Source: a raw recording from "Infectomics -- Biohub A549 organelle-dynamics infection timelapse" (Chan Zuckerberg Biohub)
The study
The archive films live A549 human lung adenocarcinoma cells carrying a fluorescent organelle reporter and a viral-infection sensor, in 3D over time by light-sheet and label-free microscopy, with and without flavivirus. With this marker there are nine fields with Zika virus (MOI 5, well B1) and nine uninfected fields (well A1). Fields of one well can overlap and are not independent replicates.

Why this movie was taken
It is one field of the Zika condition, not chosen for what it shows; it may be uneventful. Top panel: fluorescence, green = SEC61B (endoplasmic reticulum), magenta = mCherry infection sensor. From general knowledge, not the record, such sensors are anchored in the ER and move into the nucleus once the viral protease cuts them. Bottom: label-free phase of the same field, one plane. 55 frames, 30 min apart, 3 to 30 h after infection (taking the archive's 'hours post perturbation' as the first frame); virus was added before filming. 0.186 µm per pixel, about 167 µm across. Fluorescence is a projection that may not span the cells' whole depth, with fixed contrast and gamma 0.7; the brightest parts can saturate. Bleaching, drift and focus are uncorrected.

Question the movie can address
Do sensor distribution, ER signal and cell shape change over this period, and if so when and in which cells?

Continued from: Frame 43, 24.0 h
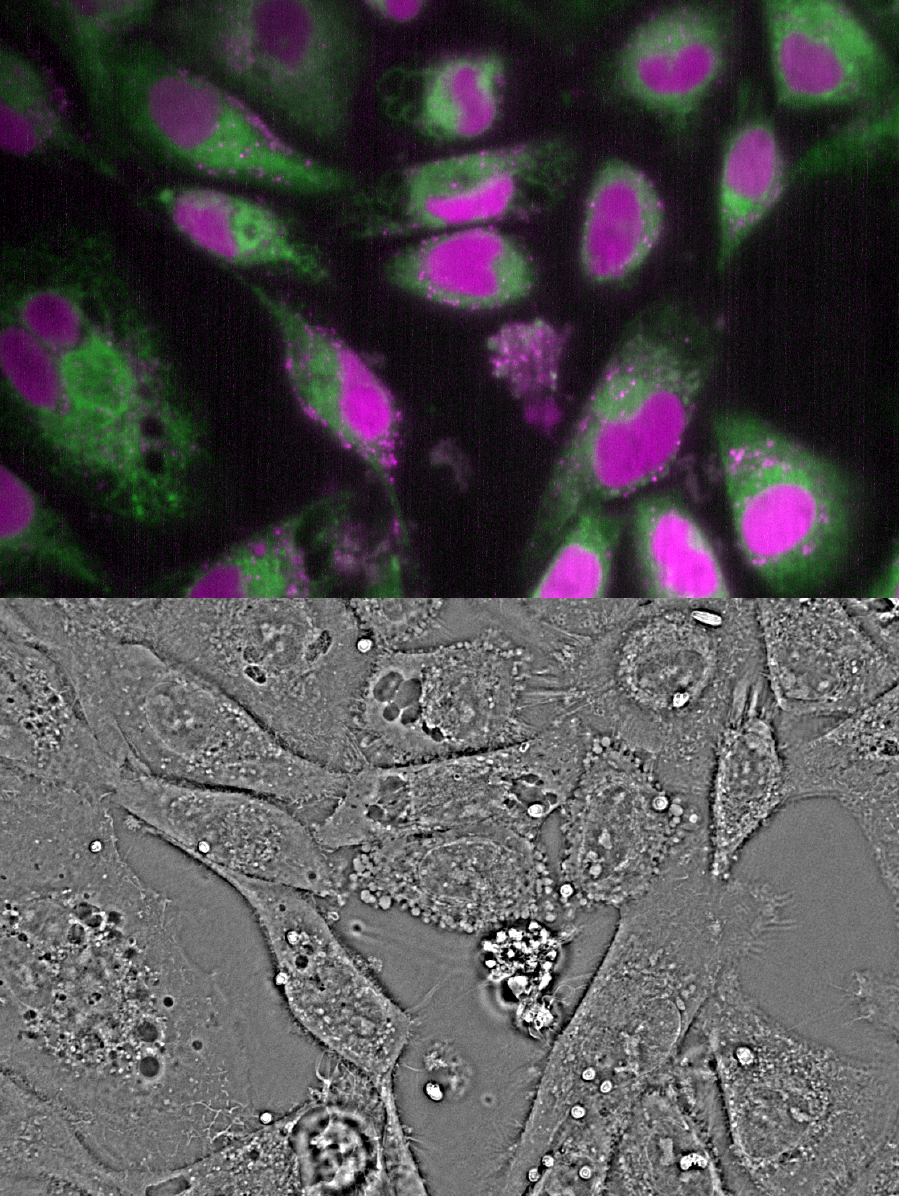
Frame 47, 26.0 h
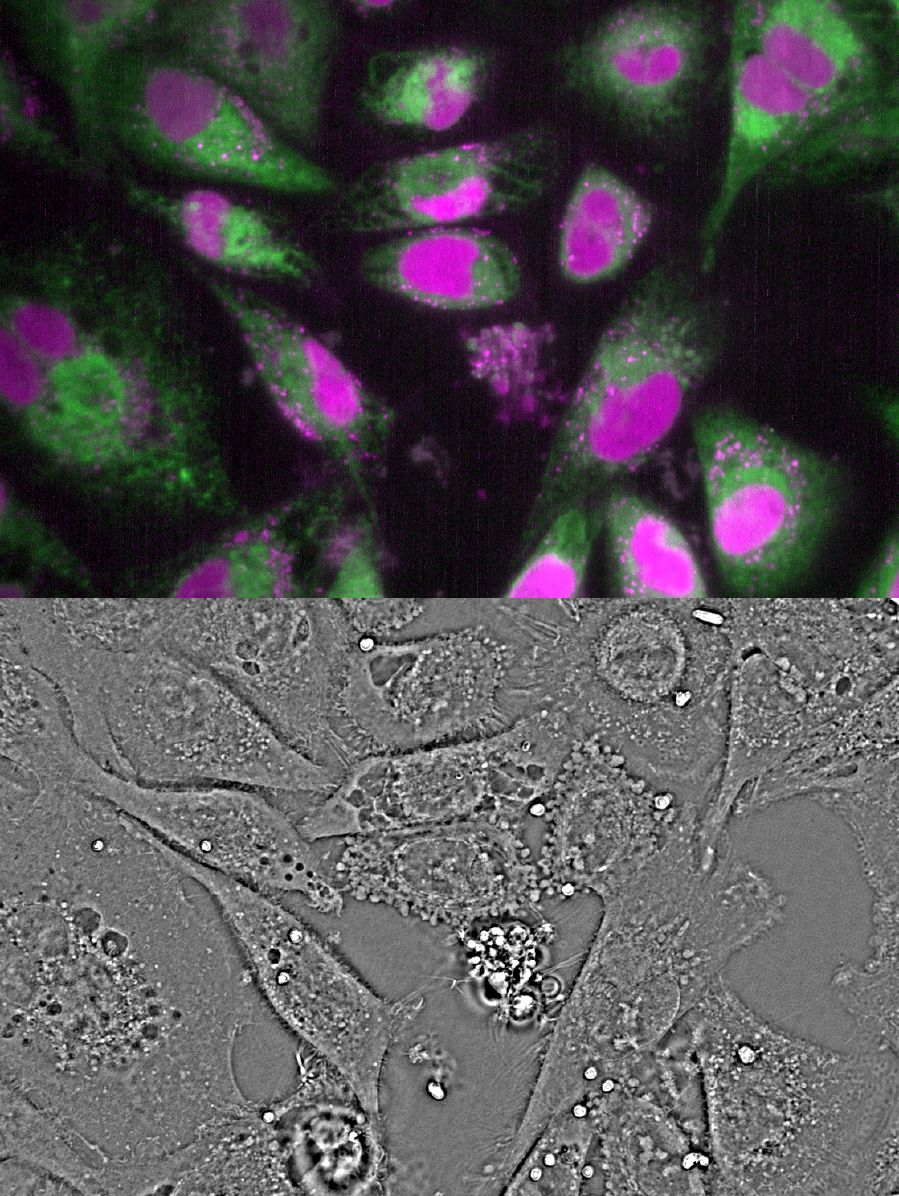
The two daughters of the prolonged mitosis draw back together. A bridge still joins them at 24.5 h; by 25 h the slender one has pulled against its larger sister, and by 26 h two nuclei lie side by side within one apparent outline. Failed abscission with regression to one binucleate cell is likely, although close overlap is possible. Two sisters in an uninfected field also rejoin, so this need not be viral.

Juxtanuclear ER remains pressed against many nuclei. In the cell right of the lower central daughter, its true sister, a SEC61B-positive line, faint at 24.5 h, sharpens by 26 h and divides its sensor-filled nucleus into two lobes. It is probably an envelope fold, since neither lobe separates. The upper-row cell's nucleus also narrows and becomes more deeply cleft, while the lower central daughter keeps its notch. Large SEC61B-rimmed vacuoles persist at both ends of the cell above it. Nuclear sensor stays high, several-fold above the uninfected ratio.

The small colony cell's several vacuoles give way to one large cavity by about 25 h, which looks angular and smaller by 26 h, suggesting fusion followed by partial collapse. The large binucleate cell spreads a thin lamella across most of the gap toward the first vacuolated cell, so it remains motile despite its vacuoles.

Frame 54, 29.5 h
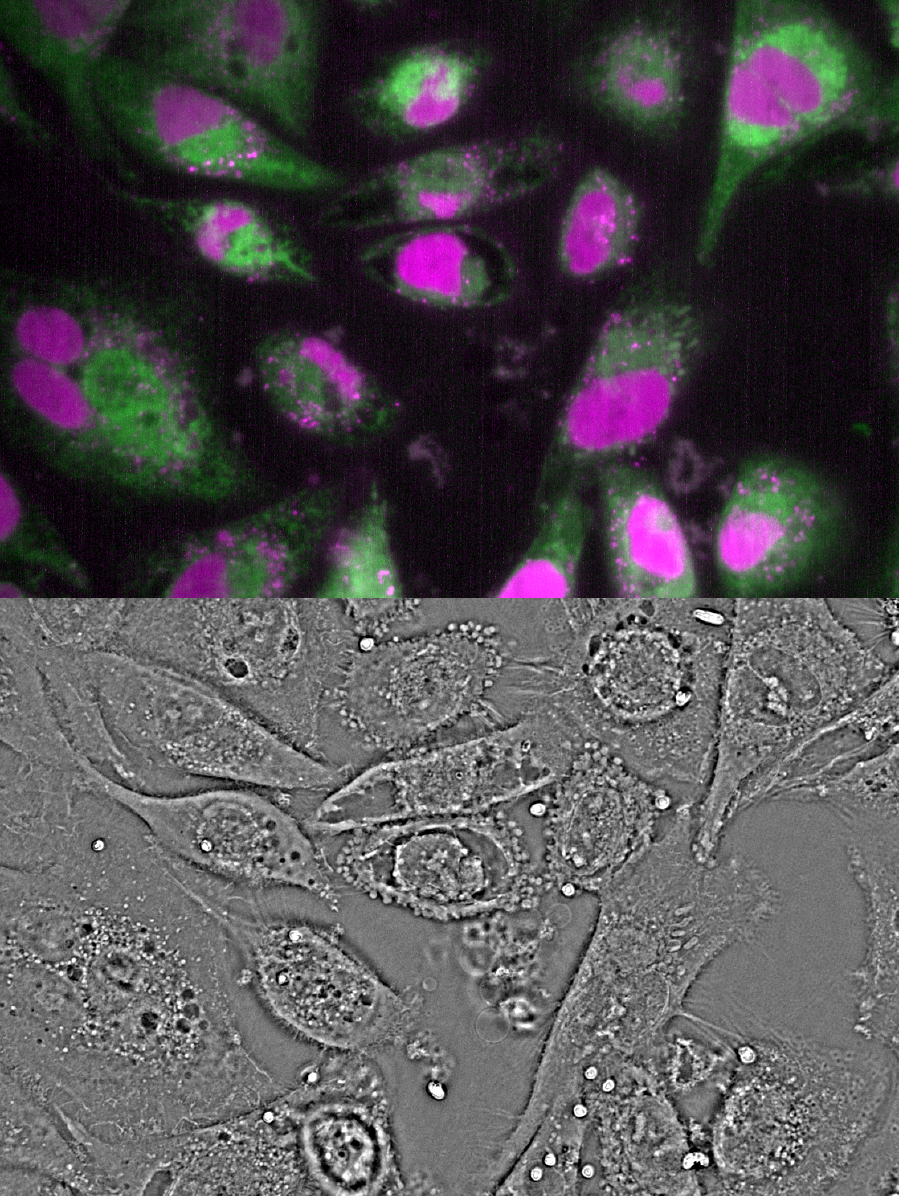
Vacuolation now joins nuclear distortion in several exposed cells. In the lower central daughter, the perinuclear clefts seen at 19 to 23 h reopen from about 26.5 h and become a sharp SEC61B-free crescent around the nucleus and its attached ER mass. Its position suggests swelling of a perinuclear compartment, possibly dilated ER, nuclear envelope or endosome. In other work, Zika causes ER-derived vacuolation and paraptosis-like death [PMC6971992], but this cell keeps its outline and a nucleus still gaining sensor. In the vacuolated cell above it, the sensor-positive nuclear area shrinks to a small patch beside ER, and the round-nucleus cell in the upper row shows similar loss as small vacuoles ring its nucleus. These are local losses in stressed cells, through nuclear shrinkage, leakage or overlying ER, against high nuclear sensor in intact neighbours.

The first vacuolated cell, left of the corpse, retracts its long ends after 27 h, becoming a vacuole-filled oval with a thin, irregular nucleus, probably under stress rather than dividing. The corpse loses its sensor and bright phase contrast by 26.5 h, consistent with membrane rupture. The small colony cell's cavity disappears by 28.5 h, supporting collapse, while its nucleus stays deformed. The two sisters at the right edge still share one outline.

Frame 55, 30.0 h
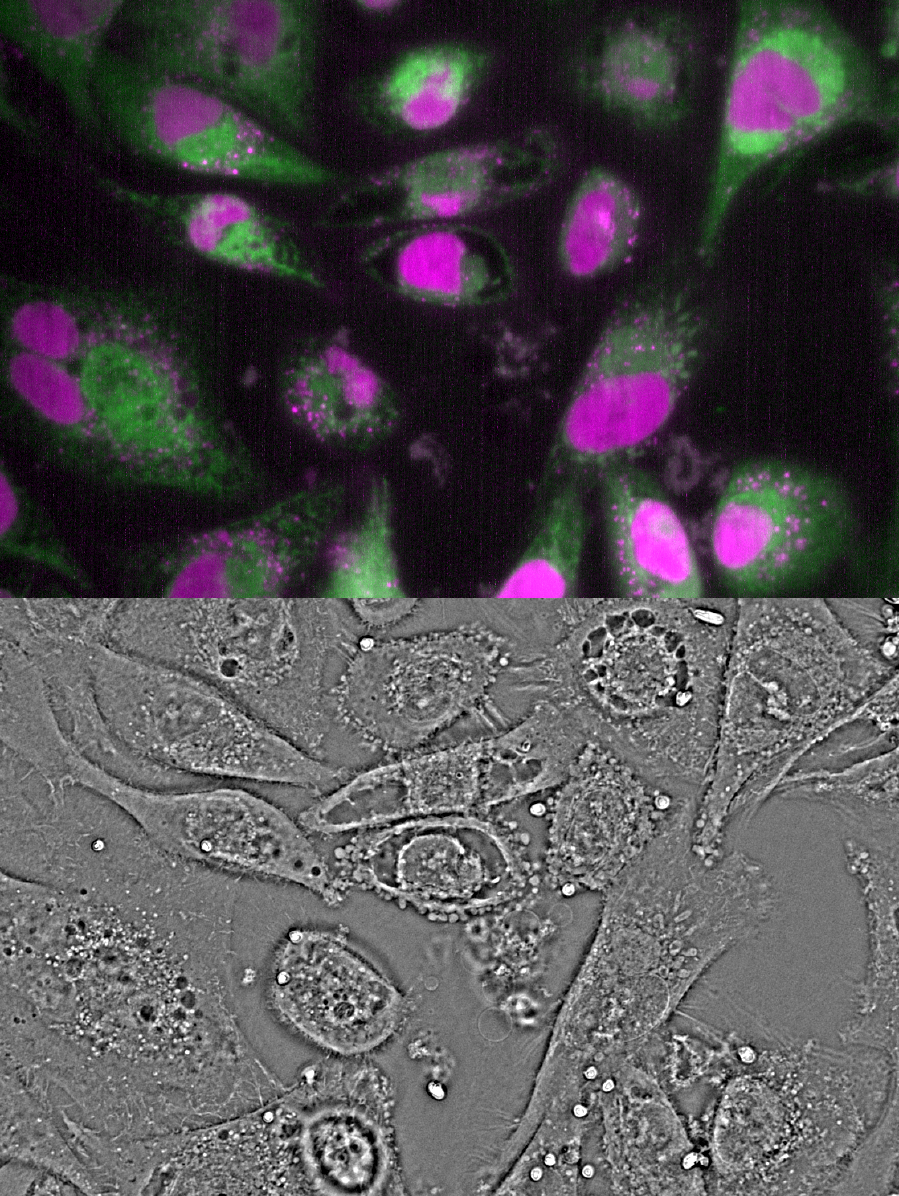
Vacuolation spreads and enlarges in the last half hour, as one stressed cell contracts further. In the round-nucleus cell of the upper row, small perinuclear vacuoles become a ring of large, clear compartments, probably by swelling or fusion, while its nuclear sensor patch fades; a focus shift may sharpen the ring. The vacuolated cell above the lower central daughter keeps large SEC61B-free spaces at its ends, and the lower central daughter keeps its perinuclear crescent and a bright nucleus. These changes fit the ER-derived vacuolation known for Zika [PMC6971992], but endosomal swelling or light stress remains possible.

The first vacuolated cell, left of the corpse, rounds into a smooth-rimmed oval. Its misshapen nucleus still holds sensor, arguing against completed envelope breakdown, and no blebs mark death.

Most intact nuclei now outshine their cytoplasm. In the bean-nucleus cell, which never divided, the nuclear ratio has gone from about 0.5 at 3 h to 2.4. In three uninfected fields nuclei stay near 0.5 to 0.6 throughout, even as cytoplasmic sensor puncta build up, which argues against leakage, reporter build-up or illumination and makes protease cleavage the best explanation.

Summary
Zika translates and replicates on ER membranes. SEC61B marks that ER, and the sensor is thought to be ER-anchored until viral protease frees it to enter the nucleus. At 3 to 6.5 h, ER filled spread, motile cells and nuclei held about 0.56 of their cytoplasm's sensor, as in uninfected cells. From 7 to 8 h sensor moved steadily into nuclei, matching the cytoplasm by about 11.5 h and exceeding it about 1.5-fold by 16.5 h and 1.8-fold by 21.5 h. Cells kept dividing (by 3.5, 7.5, 11, 16.5 and 21.5 h). Nuclear sensor dispersed at envelope breakdown and returned within about an hour of division, so much of it was soluble. Probable apoptosis removed two cells, at 13 and 17.5 h; a rounded body at the lower edge from 24 h may be a third. ER masses indented nuclei from about 16 to 19 h. Perinuclear clefts opened at 19 h in one cell, closed by 24 h and reopened from 26.5 h, as vacuoles spread to others. Many cells ended compact but intact.

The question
Yes, all three features changed. Sensor moved first, from about 7 to 8 h, in nearly every measurable cell, including the undivided bean-nucleus cell (ratio about 0.5 to 2.4). A second Zika field rose similarly, while three uninfected fields stayed near 0.5 to 0.6 for 27 h and their daughter cells rebuilt dark nuclei. Leakage, reporter build-up and mitosis are therefore poor explanations, and protease cleavage is likely, with one well per condition as the limit. SEC61B gathered beside nuclei in the central daughters, the thicker daughter, upper-row, bean-nucleus and binucleate cells. Early shape changes were motility and mitosis; compaction and large perinuclear spaces came later. Uninfected cells also move, divide, occasionally die and carry small dark vacuoles; large perinuclear clefts were not evident there.

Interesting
ER masses indented nuclei hours after the sensor rise, and some clefts relaxed. Zika concentrates ER into perinuclear replication compartments, whose movement did not need microtubules or actin in one study [PMC10754076], so the growing ER mass itself may press on the envelope. The deformation is certain, its viral origin likely but unproven. Staining for NS3 and double-stranded RNA in matched infected and uninfected cells would test this.

Clear spaces formed, closed and reformed as a crescent in the lower central daughter, and appeared as a ring in an upper-row cell where nuclear sensor faded. Swollen ER or endosomes could explain the spaces, and a leaking or shrinking nucleus the fading. I am confident of the vacuolation but unsure of its link to sensor loss. ER-lumen and endosome markers, with an independent nuclear-import reporter, could separate these.

One upper-row cell took 2.5 to 3 h from rounding to division, and its blebbing daughters recovered, then drew back together by 26 h, probably through failed abscission. Infection or light may delay mitosis, but this is one cell, and uninfected sisters also rejoined once. Chromosome, spindle and membrane imaging across infected and uninfected fields, at several light doses, would test it.

